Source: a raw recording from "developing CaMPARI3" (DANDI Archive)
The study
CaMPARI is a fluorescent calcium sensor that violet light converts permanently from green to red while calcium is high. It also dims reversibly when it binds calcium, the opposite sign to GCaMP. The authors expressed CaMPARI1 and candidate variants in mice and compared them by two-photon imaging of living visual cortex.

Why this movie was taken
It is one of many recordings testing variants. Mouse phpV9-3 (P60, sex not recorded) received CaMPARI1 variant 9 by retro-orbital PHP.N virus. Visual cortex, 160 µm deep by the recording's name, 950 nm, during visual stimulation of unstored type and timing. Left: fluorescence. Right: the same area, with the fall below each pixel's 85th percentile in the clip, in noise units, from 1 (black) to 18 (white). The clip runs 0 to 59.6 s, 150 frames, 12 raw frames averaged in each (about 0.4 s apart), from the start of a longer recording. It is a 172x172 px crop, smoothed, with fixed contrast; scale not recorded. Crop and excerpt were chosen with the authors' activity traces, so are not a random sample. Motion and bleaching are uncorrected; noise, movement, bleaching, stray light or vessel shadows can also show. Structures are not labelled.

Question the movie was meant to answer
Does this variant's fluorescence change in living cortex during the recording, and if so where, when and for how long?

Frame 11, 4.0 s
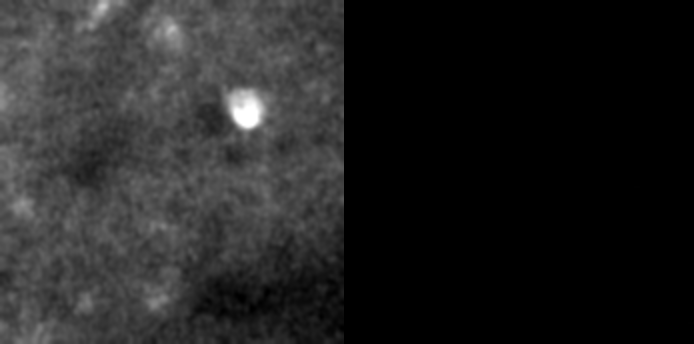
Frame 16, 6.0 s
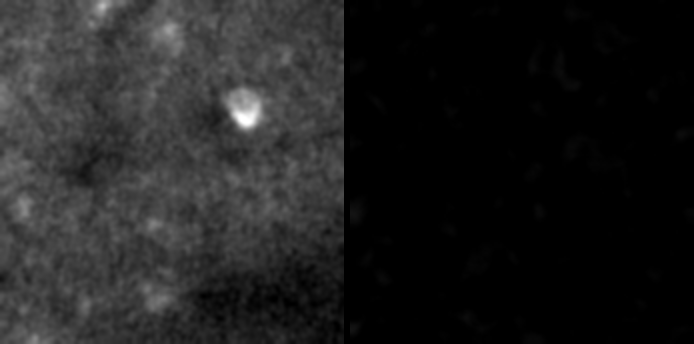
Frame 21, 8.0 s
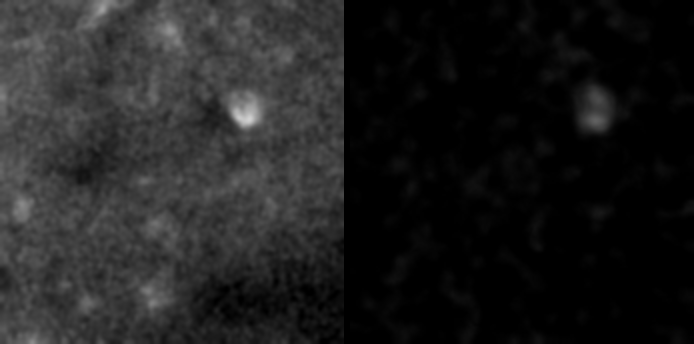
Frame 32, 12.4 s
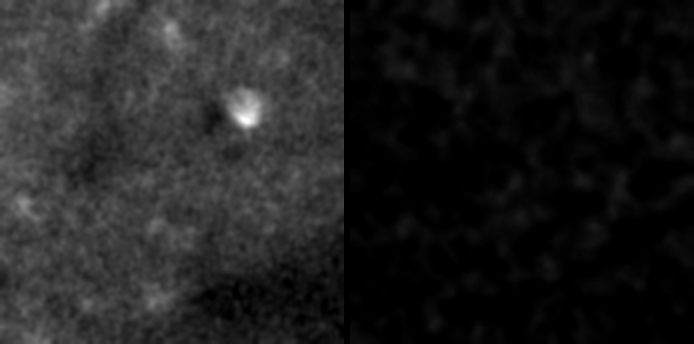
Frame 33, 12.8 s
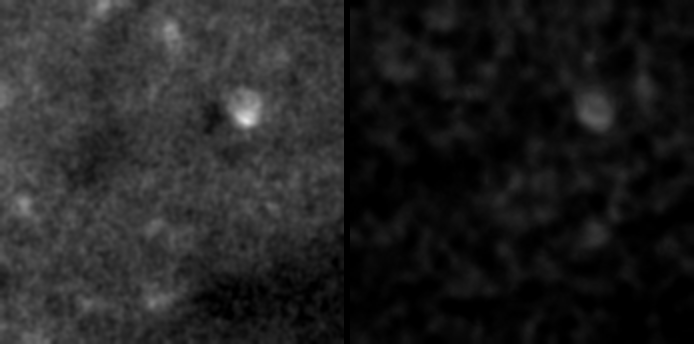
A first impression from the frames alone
Onsets and recoveries both fit a 4 s on, 4 s off cycle. Seen: the soma's falls start near 4, 12, 20, 28 and 36 s, with a further step near 44 s. Several recoveries begin near the half-cycle: the dip shrinks after 8.4 s, eases after about 16 s, leaves its plateau after 24.0 s and drops abruptly after 48.0 s. The earlier notes stressed onsets, but the ends also look paced. Inference: calcium stays up while a roughly 4 s drive lasts and clears when it stops, so the plateaus would be sustained stimulus-driven firing rather than slow sensor release. The fourth and fifth dips begin to recover before 32 and 40 s and the seventh lasts to about 55 s, so the fit is not uniform. The stimulus was not stored.

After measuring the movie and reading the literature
Dimming starts every 8 s; endings are looser
In one mouse, a bright visual-cortex neuron began to dim at five of the seven moments expected from an 8 s clock, which fits this sensor group's published 4 s grating and 4 s grey screen, but the endings are less sharply timed and the movie cannot tell steady firing from slow release of calcium by the sensor.

What could not be tested comes first: there is no stimulus log, only 60 s of a 321 s recording, and no kinetics for this variant. The cause of the rhythm and the cause of each dip's length are therefore inferred.

Seen: the neuron, whose sensor dims when calcium rises, starts to dim at 4, 12, 20, 28 and 36 s, five of seven ticks of an 8 s clock. The ticks at 44 and 52 s fail, and extra falls near 26, 41-42, 49 and 57 s come in the supposed off period. Tissue across the field falls at the same early ticks, by 2-10% against about 26% in the cell. The image hardly moves, and the drop scales with brightness, so motion or screen light does not explain it. Averaging and smoothing can shift an edge by about a frame but cannot make an 8 s spacing. The excerpt was chosen for a clear dip, so this cell is not typical.

The endings are looser. The mean of cycles 2-5 is nearly flat from 2.0 to 3.6 s after onset, then climbs. Recovery speeds up after 4 s in seven of seven cycles, also after subtracting local tissue, but seven of seven appears at another shift too, where the trough turns. Troughs fall anywhere from 0.8 to 4.0 s after onset, and six fast rises are no more clock-like than shuffled intervals.

One of five other movies repeats the onsets: the same mouse, where a second cell falls at six of seven ticks, though its late recovery breaks the pattern. None of four movies from other mice shows it at the assumed phase, but their trigger offsets are unknown.

The likeliest drive is the visual stimulus. The nearest paper opened, PMC9871923, used the same sensor family, wavelength, frame rate and image size, with 8 directions for 4 s followed by 4 or 8 s grey, five times. Forty 8 s trials last 320 s and this recording 321.3 s.

Sustained firing against slow release stays open. CaMPARI1 unbinds at 0.29 per s in vitro; drives from 0.5 to 5 s fit the soma about equally, and tissue prefers a brief drive. Slow early and faster later recovery in cycles 2-4 favours some persisting calcium, but saturation could look alike, and cycle 5 recovers early.

So this is an ordinary stimulus-paced response in one mouse, on a published protocol. What remains new is small: this variant's example, and a soma that holds its dip while nearby tissue rebounds early.

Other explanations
1. Brief onset response plus slow sensor release, no sustained firing, about 0.25. For: CaMPARI1 unbinds at 0.29 per s in vitro (about 3.4 s); tissue is fitted better by a 0.5 s drive with 5 s release (R2 0.93) than a 4 s drive (0.90); soma fits cannot separate drives of 0.5 to 5 s (0.844-0.860). Against: recovery speeds up after +4 s. Variant 9's kinetics are unknown.
2. Saturation, a flat floor until calcium falls near the sensor's affinity, about 0.15. For: a flat floor then faster recovery. Against: would not by itself tie the turn to +4 s. Not excluded.
3. Off responses or spontaneous activity. For: falls near 26, 41-42, 49 and 57 s lie in the supposed grey. Against: cannot explain five on-tick knees. Likely a contributor; about 0.1 as the whole account of the timing.
4. Neuropil light in the soma. For: both fall together (r 0.72). Against: soma drops about 106 raw units, tissue about 16, and subtraction leaves the pattern. About 0.03.
5. Motion, screen light or bleaching. For: a decay shapes 0-8 s. Against: a check. About 0.02.

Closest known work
Nearest: PMC9871923, passages opened. Same: CaMPARI1 dims during a grating in V1, with 4 s grating and 4 or 8 s grey. Differs: local AAV, not PHP.N variant 9; no analysis of end times in what I read. Left as new: only this variant's example and the timing of its endings, on one cell here and one more in the same mouse.
PMC6202339, opened: CaMPARI2 dims to 4 s gratings with 8 s blank; gives CaMPARI1 unbinding 0.29 per s. Differs: other sensor, 12 s cycle.
PMC10570384, opened: 4 s grating and 4 s grey, 30 frames per second; differs: jGCaMP7s.
PMC5519560, opened: coherent, reliable neuropil responses to gratings in mouse V1; differs: about 0.5-0.6 s gratings, other indicators.
PMC3777791 could not be opened.

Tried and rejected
Against the reading: ticks 44 and 52 s fail; off-period falls; 7 of 7 speeding-up also occurs at another shift; interval shuffles not significant for falls (p=0.19) or rises (p=0.70) in the soma, or tissue falls (p=0.13); tissue speeds up after +4 s in only 4 of 7 cycles and the second recording's cell in 5 of 7; periodogram peak 7.7 s; drive-length fits undecided. The red-noise p below 0.001 at 8 s rests on an assumed noise model. Test windows were chosen after seeing the claim. Not runnable: stimulus log, the remaining 260 s, unsmoothed raw frames, variant 9 kinetics. Searches for CaMPARI3 and the original CaMPARI paper failed.
Processing: 12-frame averaging and 0.4 s smoothing can shift an edge by about a frame but cannot create 8 s spacing; the left panel does not use the percentile baseline. Crop and excerpt were chosen for a clear dip, which favours a strongly responding cell, and 60 s gives only seven cycles.

